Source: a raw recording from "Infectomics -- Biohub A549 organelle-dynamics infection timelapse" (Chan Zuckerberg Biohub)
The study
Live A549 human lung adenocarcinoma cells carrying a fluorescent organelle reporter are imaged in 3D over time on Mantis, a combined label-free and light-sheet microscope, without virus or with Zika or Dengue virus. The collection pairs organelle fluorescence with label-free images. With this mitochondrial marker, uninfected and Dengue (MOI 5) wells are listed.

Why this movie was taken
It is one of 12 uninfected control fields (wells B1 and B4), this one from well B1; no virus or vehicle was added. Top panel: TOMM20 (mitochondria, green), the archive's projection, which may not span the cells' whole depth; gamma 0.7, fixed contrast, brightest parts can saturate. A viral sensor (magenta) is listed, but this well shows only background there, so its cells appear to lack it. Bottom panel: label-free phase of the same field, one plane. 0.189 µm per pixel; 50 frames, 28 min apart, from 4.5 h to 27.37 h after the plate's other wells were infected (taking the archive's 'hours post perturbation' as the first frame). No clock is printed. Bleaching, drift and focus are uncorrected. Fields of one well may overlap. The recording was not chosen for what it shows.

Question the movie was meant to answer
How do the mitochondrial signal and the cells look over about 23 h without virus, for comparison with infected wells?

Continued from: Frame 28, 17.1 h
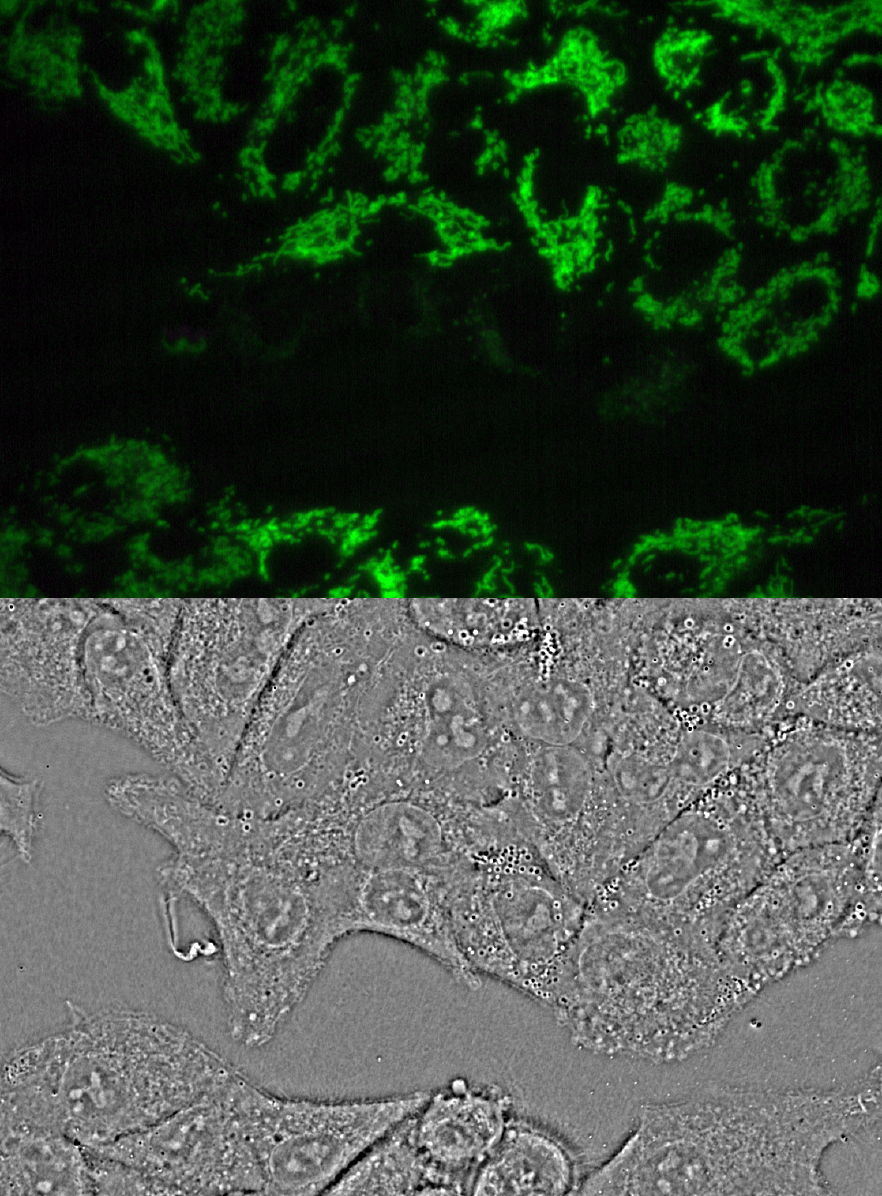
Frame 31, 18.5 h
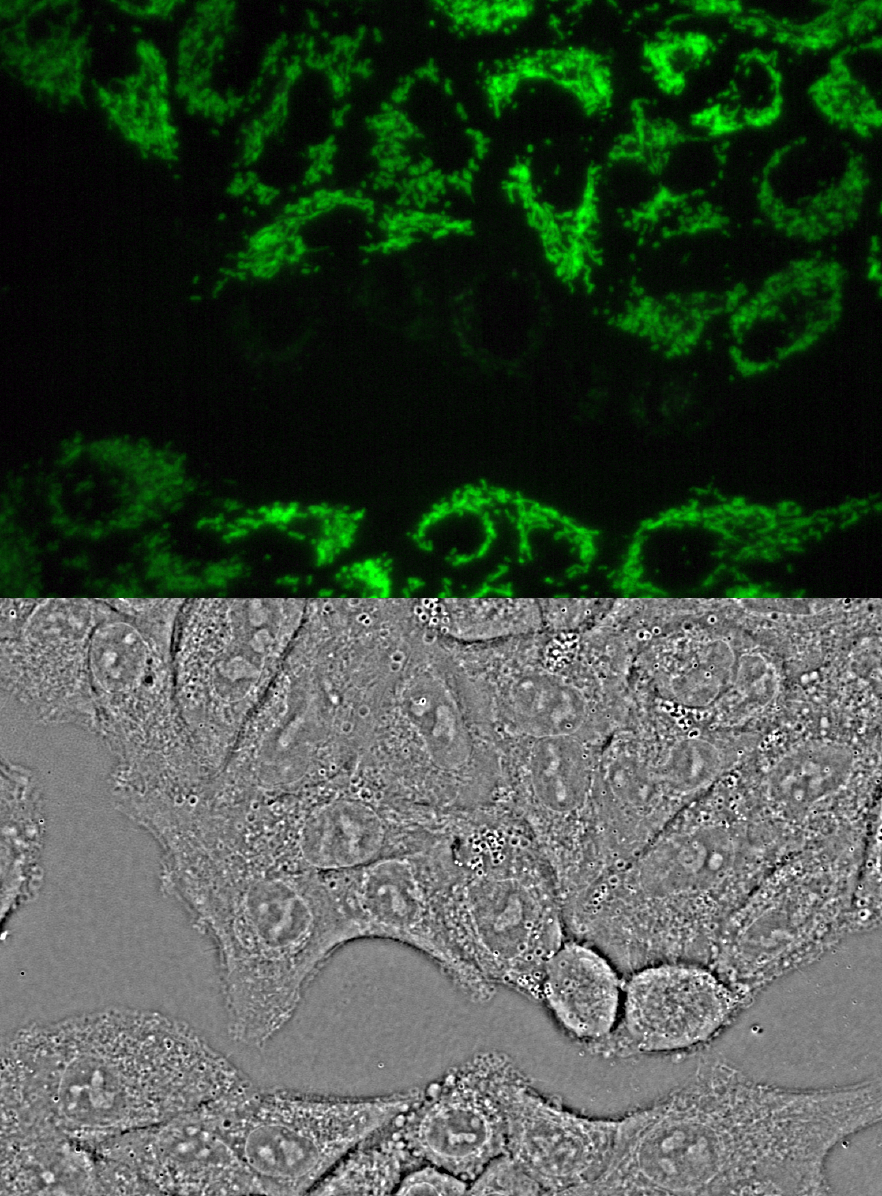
A weakly labelled cell at the upper island's edge goes through mitosis within about an hour. It is flat with a large nuclear outline at 17.6 h, a sphere on short retraction fibres at 18.0 h, and two separate, still-rounded daughters by 18.5 h. Both carry only faint TOMM20 signal, again consistent with low reporter expression being inherited.

In the lower island, the two rounded cells return to interphase. The former dome spreads around a clear nucleus with nucleoli by 17.6 h, its edge beaded with refractile vesicles or blebs. Its neighbour, still a compact, smooth-surfaced body at 17.6 h with only a small dim mitochondrial cluster, has a nucleus by 18.0–18.5 h and its mitochondria reopen into an arch and then long threads. Rounding and recovery in about an hour fit mitosis, but no sister is clear inside the field, so transient contraction remains possible.

The brightest cell's nucleus moves roughly 10 µm farther toward the leading side. Its mitochondria shift with it, and those behind line up in parallel threads, probably along microtubules.

The leading daughter fills the bay between its arms with ruffled membrane. The refractile fragment and its faint signal have gone, supporting debris, while another cell enters the gap.

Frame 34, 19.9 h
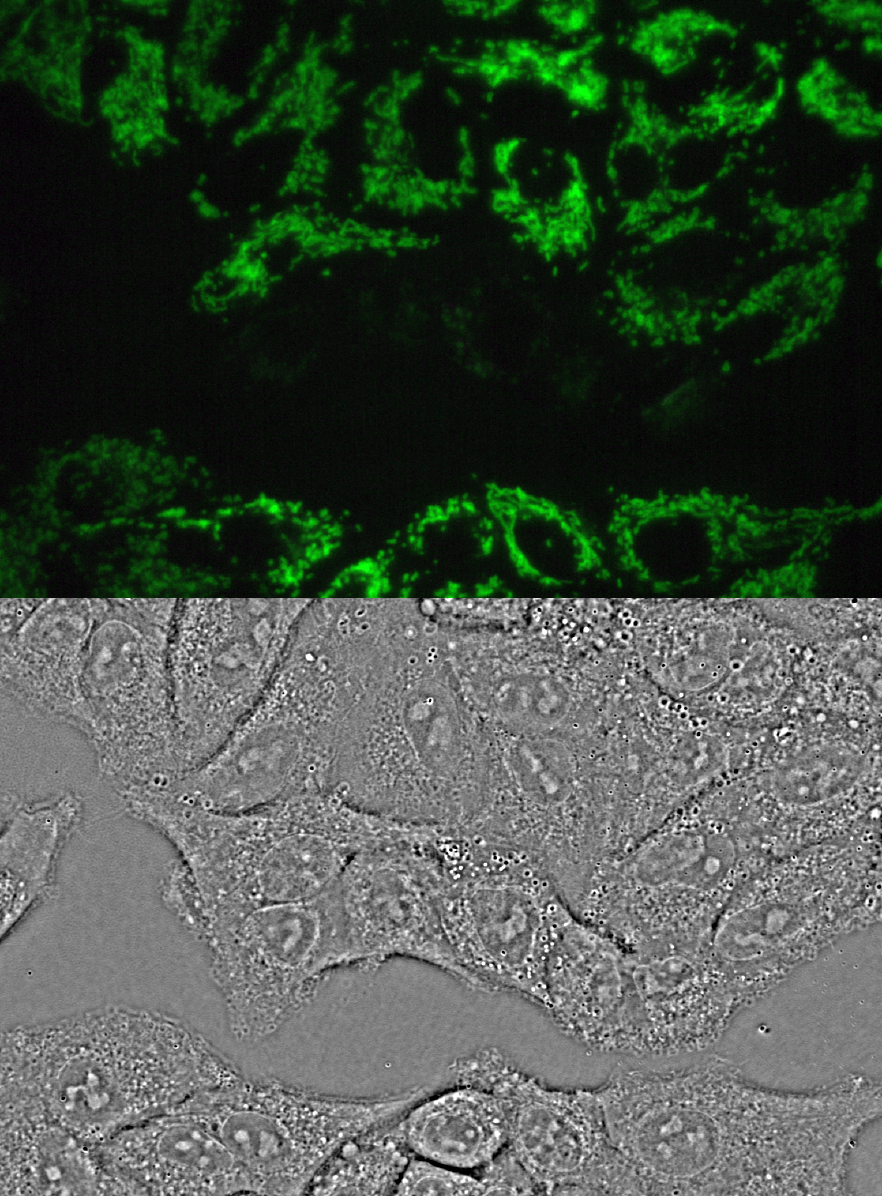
The newly divided edge pair returns to interphase. Both daughters begin flattening by 19.0 h, show nuclear outlines by 19.4 h and are spread by 19.9 h, their ruffled margin almost meeting the lower island. Their TOMM20 signal stays faint. Deeper in the same island, two granule-rich rounded bodies separated by a cleft stand at the field border at 19.4 h and have flattened by 19.9 h, so another cell there probably divided, mostly out of view.

In the lower island, the two recently respread cells behave differently. One keeps long threads that wrap its nucleus by 19.9 h. The other, the former dome, draws in again to a compact, sharply outlined shape, and its closed mitochondrial ring breaks into short pieces. It still has a nucleus and nucleolus only about three hours after it last rounded, so renewed cortical contraction is more likely than another mitosis.

The brightest cell's nucleus moves roughly 10 µm farther toward the leading daughter. Its two mitochondrial masses rejoin as one band with a trailing tail of parallel threads, probably along microtubules. The leading daughter's gap-facing arm holds its position while its upper arm narrows to a strand, probably by contraction. The separate cell in the gap extends a protrusion toward it.

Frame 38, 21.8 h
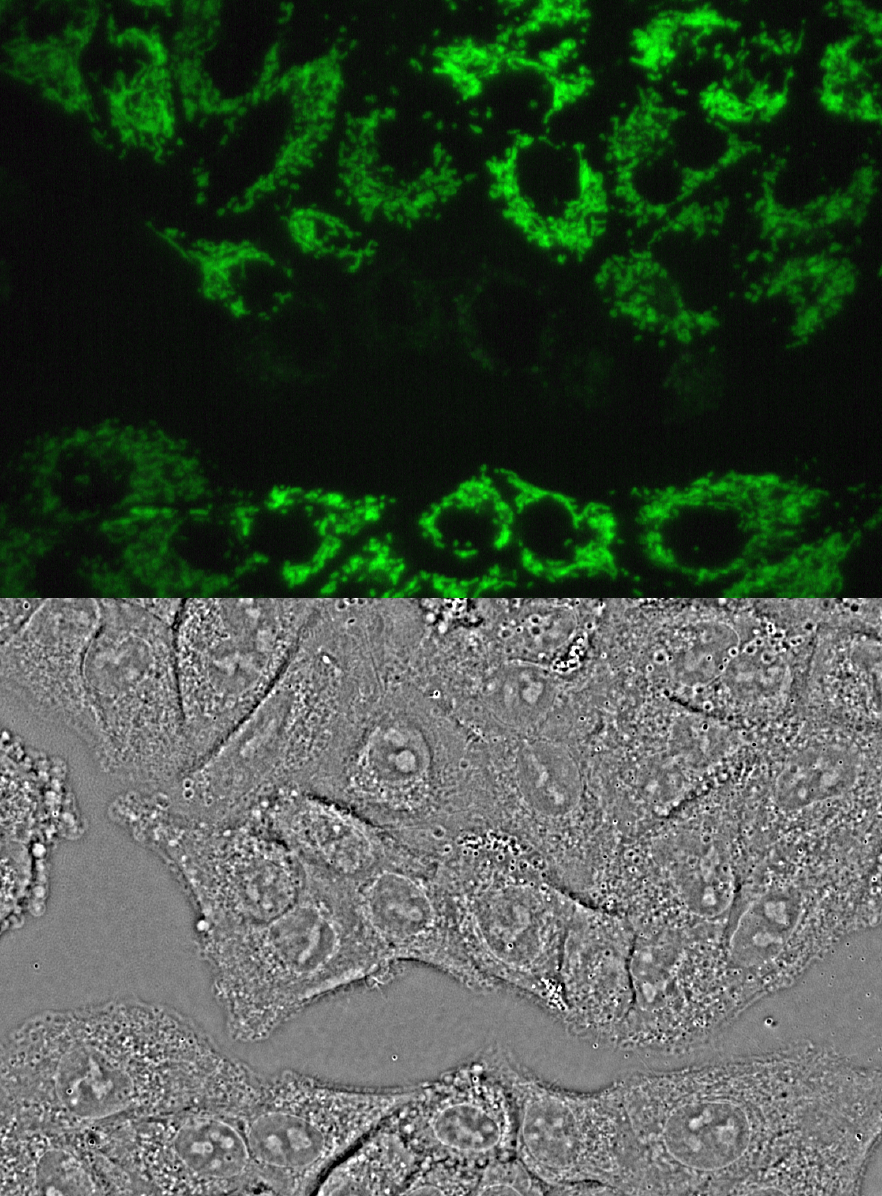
The cell that had been moving toward the leading daughter now divides. At 20.4 h it draws its trailing mitochondrial threads into a compact wedge. By 20.8 h it is a sphere with short, scattered TOMM20 pieces, and by 21.3 h two daughters lie there. By 21.8 h both are flattening with visible nuclei, and their mitochondria are gathered beside or around them, partly as threads. Its nuclear migration therefore ended in mitosis, probably having taken place at least partly in G2. One daughter has spread into the narrowed upper arm, probably along adhesion left behind.

The lower-island dome shrinks, blebs and relaxes with its nucleus and nucleoli intact and never cleaves. Its ring of short mitochondria closes again, while its neighbour keeps long threads. This favours cycles of cortical contraction over mitosis.

The separate cell in the gap narrows at 20.4 h, blebs along its whole free edge at 20.8 h, shows a thick, smooth edge at 21.3 h and blebs heavily again by 21.8 h. Respreading after division would fit, but apoptosis cannot be excluded because most of it lies outside the field.

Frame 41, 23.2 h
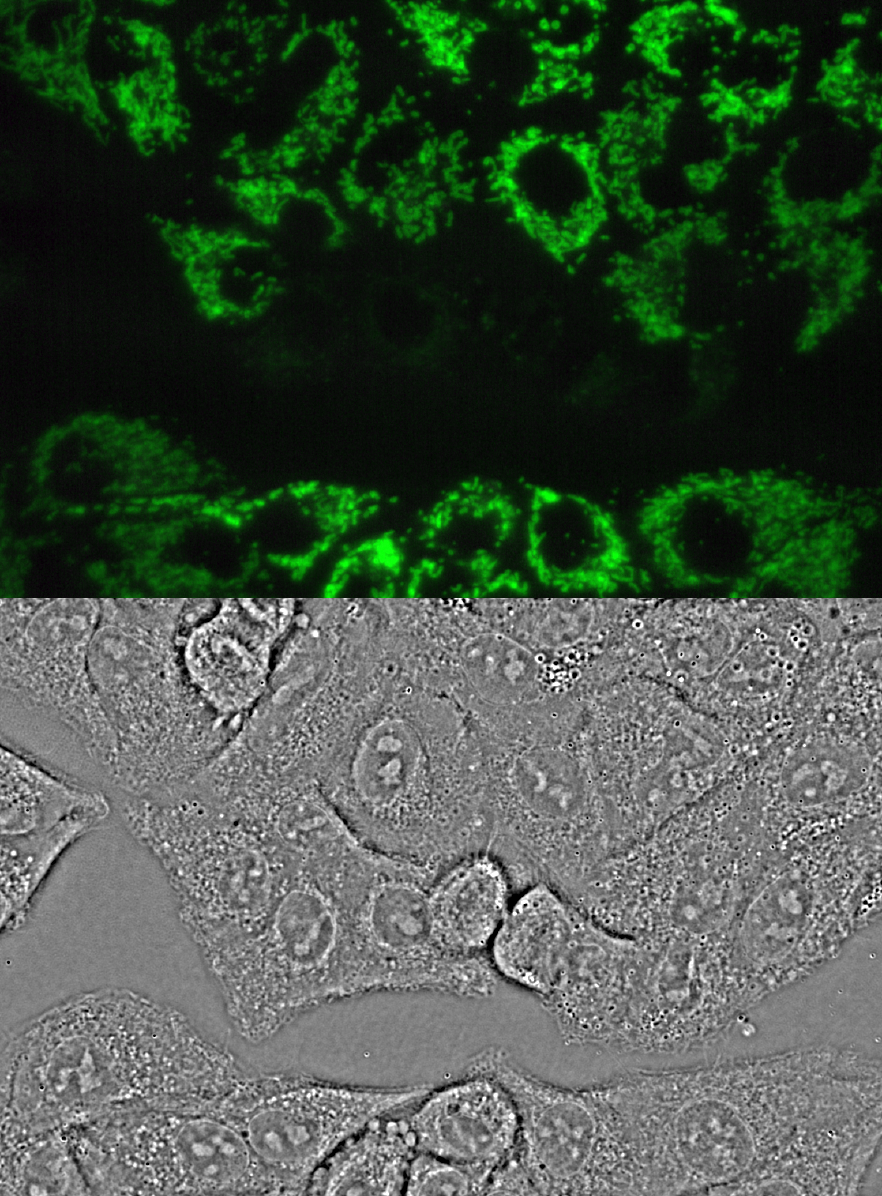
Two more upper-island cells divide almost together. The weakly labelled edge cell, still flat with a large nucleus and a faint mitochondrial ring at 22.2 h, is domed by 22.7 h and has become two thick, rounded daughters by 23.2 h, both with only sparse, faint TOMM20 spots. Farther inside, a neighbour with a clear nucleus at 22.2 h thickens and loses its nuclear outline at 22.7 h. By 23.2 h it has split into two rounded, blebbing bodies, one partly cut off by the field border, each with a dense bar facing the other. The bars are probably the separated chromosome sets of anaphase or telophase, and dispersed mitochondrial pieces surround the one in view.

The brightest cell's daughters finish flattening, and the smaller one's compact mitochondrial cluster opens into an arch along its nucleus, with some longer threads.

The separate cell in the gap stops blebbing by 22.2 h and by 23.2 h appears as two smooth-edged bodies, one reaching toward the upper island. This argues against apoptosis and favours respreading after division. The lower-island dome still keeps its nucleus without cleaving.

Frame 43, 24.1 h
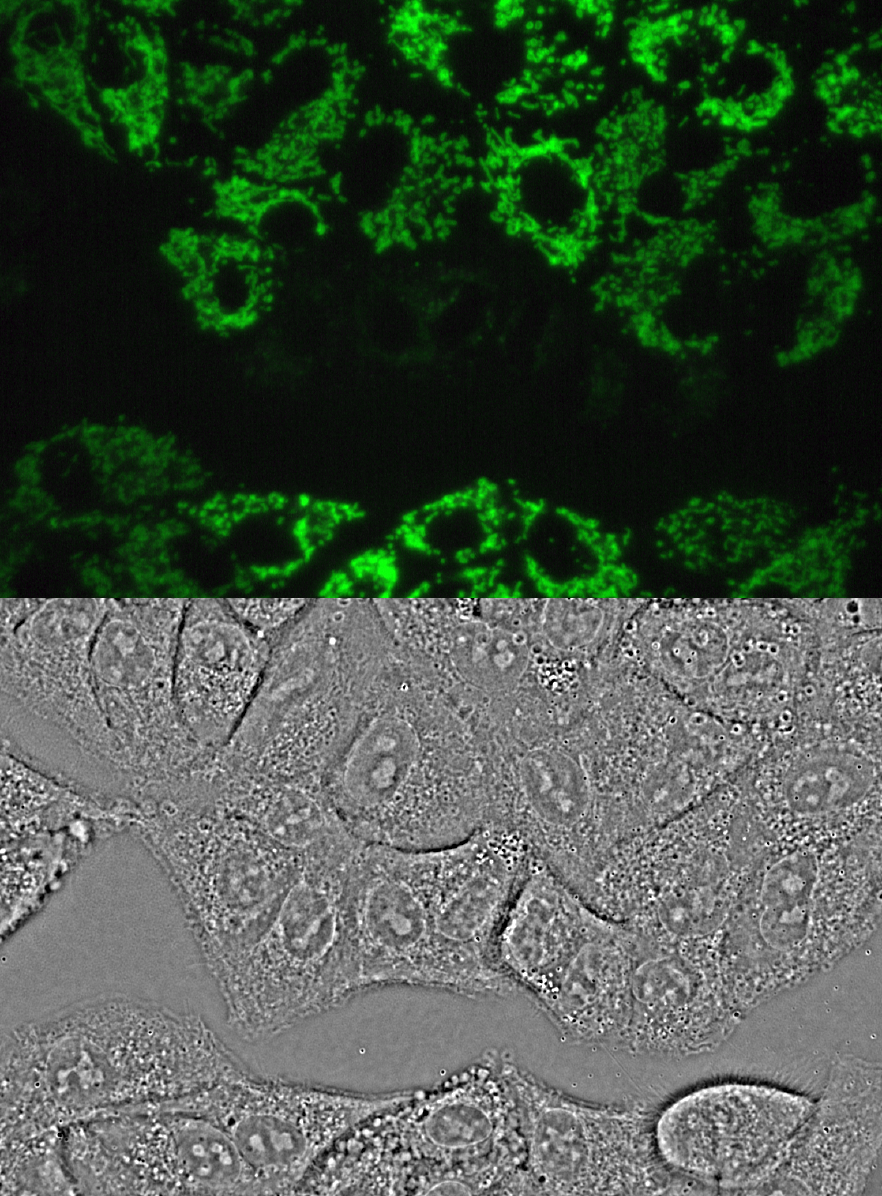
A lower-island cell enters mitosis. It has a clear nucleus with nucleoli at 23.2 h; at 23.6 h it is still flat with a mitochondrial ring, but its nuclear outline and nucleoli have become indistinct, probably prophase. By 24.1 h it is a dome trailing fine retraction fibres, with no nuclear outline and short TOMM20 pieces dispersed across it. No plate or cleavage is clear yet.

The weakly labelled edge daughters flatten by 23.6 h and show nuclei by 24.1 h, still separated by a thick boundary. The inner upper-island daughter that lies within the field is a smooth oval at 23.6 h and has a nucleus with nucleoli by 24.1 h, its mitochondria regathering beside it.

The lower-island dome spreads toward the free edge without dividing, surrounded by refractile vesicles or blebs, and its mitochondria extend with it. This again favours reversible cortical contraction.

The gap cell blebs heavily again at 23.6 h, but by 24.1 h the blebs subside, leaving a thin strand to the upper island. Recovery favours unstable cortical tension, though renewed blebbing keeps apoptosis open.

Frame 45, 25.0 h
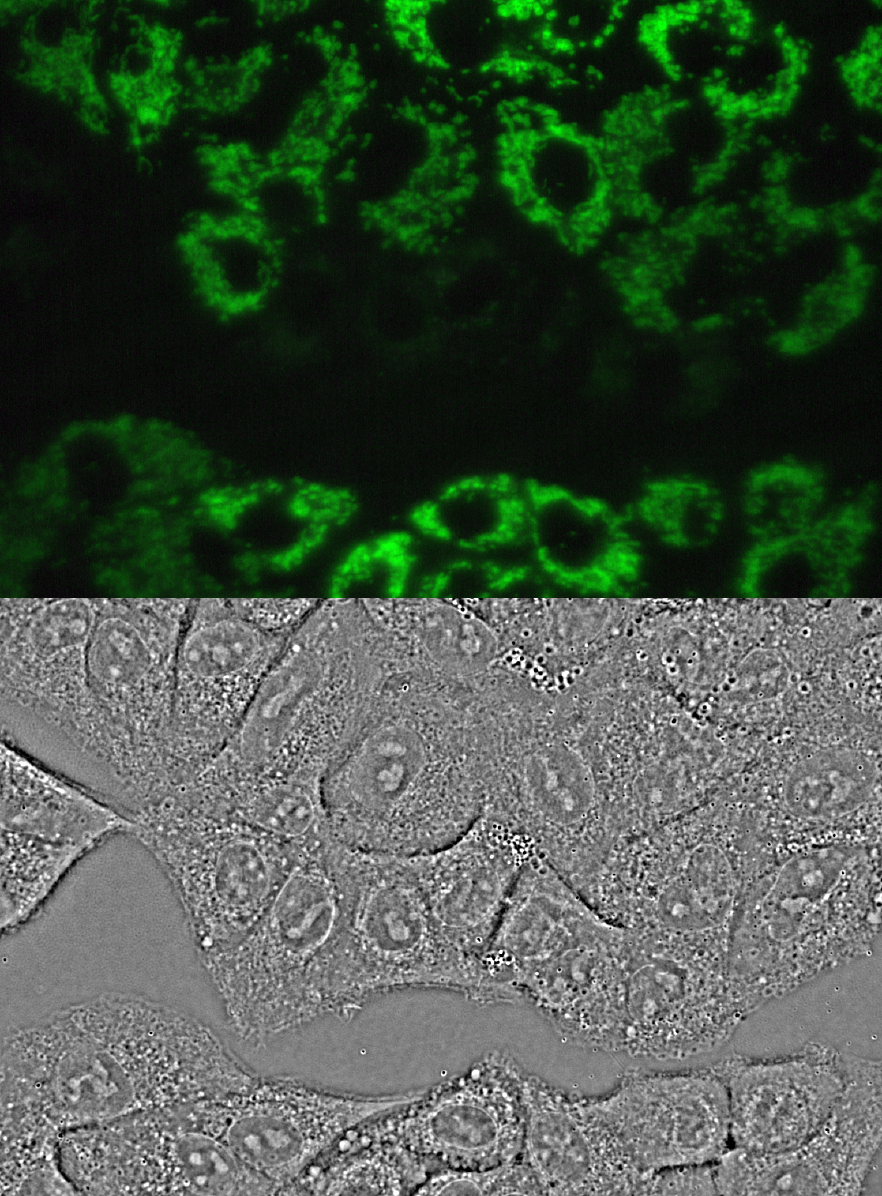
The lower-island cell's mitosis is now confirmed: its dome has become two blocky, rounded daughters joined only by a narrow contact at 24.6 h, and by 25.0 h both have flattened with visible nuclei and refilled the free edge. Each inherits a share of the TOMM20-labelled mitochondria, which go from scattered spots to rings around the new nuclei, as after earlier divisions. The whole network looks softer at 25.0 h because fluorescence focus has slipped, so this is not evidence of swelling or fragmentation.

The weakly labelled edge daughters keep flattening, and the thick boundary on their inner side thins to a finer contact. The contractile lower-island cell loses most of its surrounding vesicles or blebs, while its nucleus and mitochondrial ring persist.

The gap cell still blebs at 24.6 h, then shows smooth, concave edges converging on its attachment to the upper island. Actomyosin tension between stable adhesions probably shapes it, and this recovery again argues against apoptosis.

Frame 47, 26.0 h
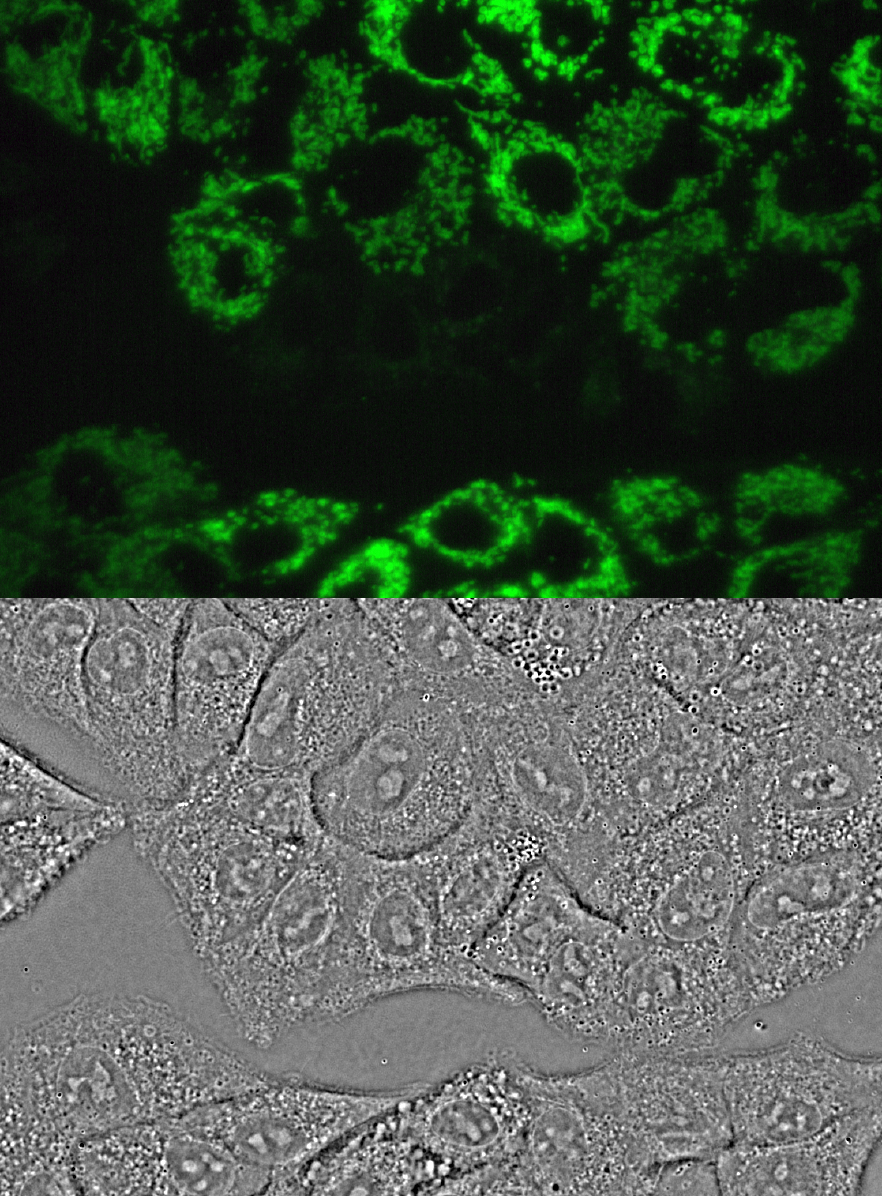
The sheet is mostly in interphase, with no new rounding or cleavage, and its free edges are closing the gap. The recently divided lower-island cells have flattened further, the thick boundary between them has thinned, and their mitochondria surround or cap the nuclei as short rods. Their margin now appears to touch the upper island, leaving a pocket of bare substrate to one side, though one phase plane cannot show whether junctions have formed.

With focus recovered by 25.5 h, separate rods and threads are visible again, supporting focus slip as the cause of the earlier softness. A small cell near the upper island's attachment to the gap cell has gathered its mitochondria into an arch beside the nucleus, probably along microtubules.

The contractile lower-island cell regains refractile vesicles or blebs while keeping its nucleus and mitochondrial ring, fitting recurrent cortical activity rather than mitosis. The gap cell stays attached, but its edge roughens again, so its recovery remains unstable.

